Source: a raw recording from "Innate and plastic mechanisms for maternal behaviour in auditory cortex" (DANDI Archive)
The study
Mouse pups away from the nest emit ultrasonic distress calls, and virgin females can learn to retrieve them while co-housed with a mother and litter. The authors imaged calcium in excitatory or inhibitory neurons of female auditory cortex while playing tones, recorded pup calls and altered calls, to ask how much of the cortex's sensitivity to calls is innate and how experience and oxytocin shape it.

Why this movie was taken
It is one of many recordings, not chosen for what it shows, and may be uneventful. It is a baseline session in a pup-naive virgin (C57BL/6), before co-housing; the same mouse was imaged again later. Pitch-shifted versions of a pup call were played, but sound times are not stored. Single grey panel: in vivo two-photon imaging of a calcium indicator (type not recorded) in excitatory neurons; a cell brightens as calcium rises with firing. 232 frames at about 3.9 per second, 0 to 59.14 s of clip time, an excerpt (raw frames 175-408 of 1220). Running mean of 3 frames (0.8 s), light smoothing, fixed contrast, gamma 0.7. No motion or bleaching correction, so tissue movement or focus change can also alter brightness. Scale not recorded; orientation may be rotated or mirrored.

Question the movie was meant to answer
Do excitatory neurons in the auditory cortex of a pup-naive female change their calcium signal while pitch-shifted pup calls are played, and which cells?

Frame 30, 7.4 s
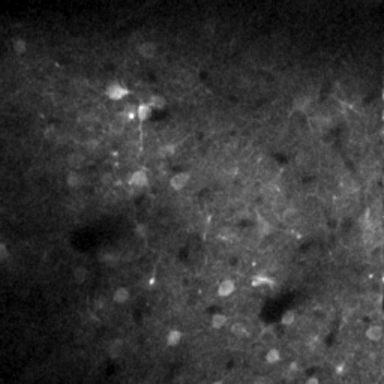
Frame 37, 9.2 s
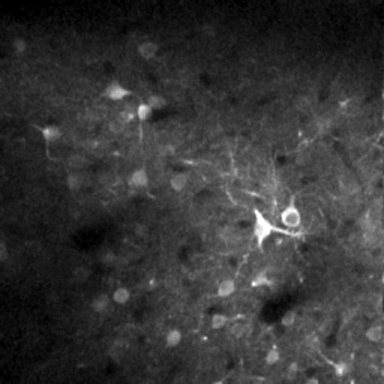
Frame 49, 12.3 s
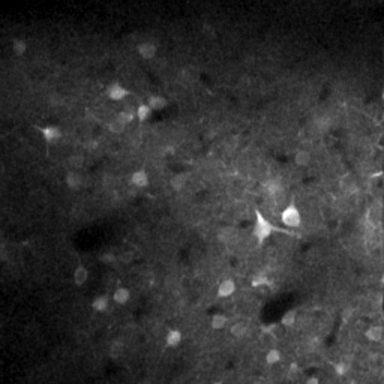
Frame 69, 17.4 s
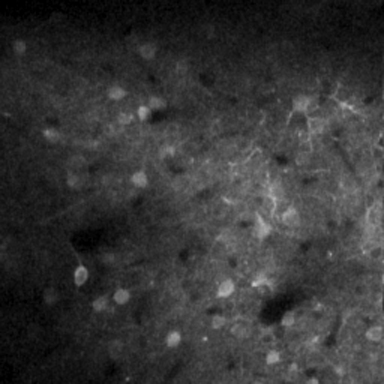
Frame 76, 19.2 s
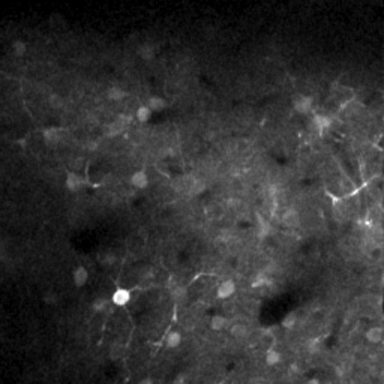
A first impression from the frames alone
The same two neurons follow every broad response in a pup-naive female. The notes report brightening of these cells at about 7.5, 17.8, 27.9, 38, 48.5 and 58.8 s, weakly at 38 s, with the diffuse rise. Most neighbours join rarely. If the sounds were pitch-shifted variants, these cells may tolerate pitch change before any pup experience. They could equally respond to any sound, to a shared temporal feature of the calls, or to a movement the sound triggers.

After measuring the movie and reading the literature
Few neurons answer every shifted pup call
In a female mouse with no pup experience, one auditory-cortex neuron lit up at 6 of 6 inferred sound times and two others at 5 of 6, and the first cell's response size repeated every third sound, as would be expected if three pitch versions of a pup call were played in rotation, although the sound log is missing.

Untested first: sound times, non-call sounds and the animal's movement are not recorded, so what the cells respond to, and why, cannot be settled here.

Two auditory-cortex neurons of a pup-naive female were said to brighten with every one of six broad responses about 10 s apart. For the first, a soma with two descending dendrites, this is right: 6 of 6. For the second, a small soma with an oblique dendrite, it is 5 of 6; at 38 s it does not exceed its own off-phase variation. A faint third soma, not listed by the reader, also manages 5 of 6, and a steady bright soma 0 of 6. Of 29 other hand-placed regions, none rose on more than 4 of 6. Regions picked blind on the first three trials, including both cells, all respond on the last three (4 of 4); in reverse, 9 of 15 hold.

The processing is unlikely to have made this. A three-frame running mean blurs onset by about a frame but cannot create a 40-frame beat, and the counts above use non-overlapping windows. No motion was corrected; evoked shifts were at most 0.15 pixel with mixed sign, and the rises survive regression. The excerpt is the real limit: six of perhaps thirty trials, in one mouse.

Rises start at raw frames that are multiples of 40, here and clearly in a second mouse; in three other movies the map correlation peaks at another phase. The session name, 71b_6st_3st_9st, suggests a prototype call shifted by 6, 3 and 9 semitones. The first cell's amplitudes pair three trials apart (51/43, 131/121, 116/94), the best of 15 pairings. Global amplitudes in four movies rank 2, 1, 2 and 2 (rank-sum p 0.0007, or 0.003 without this movie), but the idea was formed on these data. The second cell does not pair, and local spots in two other mice rank 2 to 9. I infer that three variants rotated and that the first cell answers all three, least to one.

That is pitch tolerance only in a plain sense. Broad frequency tuning or a general onset response explains all that is seen; arousal remains possible. In the later session of this mouse the plane differed and the first cell was not re-identified, so nothing follows about experience.

The source paper could not be opened; its abstract concerns tempo. The nearest paper opened tested pitch-shifted calls in marmoset cortex, and sparse responses in naive mouse cortex are known. What remains new is a single-mouse example, best judged by aligning the remaining trials and comparing tone sessions.

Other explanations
1. Ordinary broad frequency tuning or a general sound-onset response. For: no non-call sound tested; responses graded. Against: nothing measured. About 75 %; it is a mechanism for the best explanation, not an alternative to the response being real.
2. Tissue movement or focus. For: shift covariates explain R2 0.47 of A and 0.26 of B, but also 0.37 of the steady soma that does not respond. Against: rises survive regression (A 46-126 %, B 17-106 %); evoked shift at most 0.15 px with mixed sign; steady soma 0 to -6 %. Axial movement was judged only from the steady somata. About 2 %.
3. Neuropil contamination. For: surrounding neuropil also rises. Against: ring-subtracted, somata and dendrites resolved. About 2 % for A, 10 % for B.
4. Sound-triggered arousal or body movement. For: cannot be tested, no record. Against: onset within 1-2 frames of the clock; A's size repeats at lag three. About 8 %.
5. Spontaneous activity. For: one of A's six large rises is off the clock. Against: p 0.009 and 0.004; held-out test. Below 1 %.

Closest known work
NEAREST: PMC6367263 (opened in part): marmoset A1 and belt units, single calls shifted by up to 6 semitones. Same: pitch-shifted calls, tuning of single units. Differs: species, electrophysiology, no maternal question. Left as new: only the example in a pup-naive female mouse, 1 cell with 6 of 6 and 2 with 5 of 6.
PMC5830453 (opened in part): USV-tagged A1 cells in naive females and mothers; sparse A1 responses. No pitch shift in the passages read.
PMC7275866 (opened in part): pup and adult USV frequency trajectories in core and A2, incl. pup-naive females; not whole-call pitch shift in the passages read.
PMC9347310 (opened in part): layer 2/3 calcium imaging; cites invariance of complex-sound coding to frequency.
PMC4073926 (opened in part): rat A1, temporally transformed USVs; not pitch.
PMC8387235 (opened in part): pup-call responses in virgin auditory cortex increase in co-housing; no pitch shift in the passages read.
PMC2214813 (search result only): sparse sound coding. PMC4644228 (not available; known only as a citation).

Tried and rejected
First ROIs were misplaced by the title strip; corrected from a check. Saturation: none at A or B. Repeated frames: highest correlation at 5 or more frames apart 0.975, frames 48/53. Running mean: repeated with non-overlapping windows; A 6 of 6 kept, B down to 5 of 6.
AGAINST MY READING: 'smallest response over all trials' map in NV37 has more blobs at phases 15-16 (39) than at onset (11), and main itself has 21 at phase 14, so blob counts alone prove little. Trial-map correlation peaks off-clock in NV37 (phase 14), NV115 later (32) and NV108 day 2 (19). Held-out test: 6 of 15 regions chosen on trials 4-6 fail, and 5 of 31 control regions pass, all at +13 where two trials or fewer were left to test. The faint soma and B do not show clean pairing (ranks 3 and 7).
Later session of the same mouse: patch match 0.96-0.98 at two landmarks, 0.80 for B, 0.53 for A at an inconsistent offset; no every-trial response. Plane and stimulus differ and no clock was found, so neither repeat nor refutation.

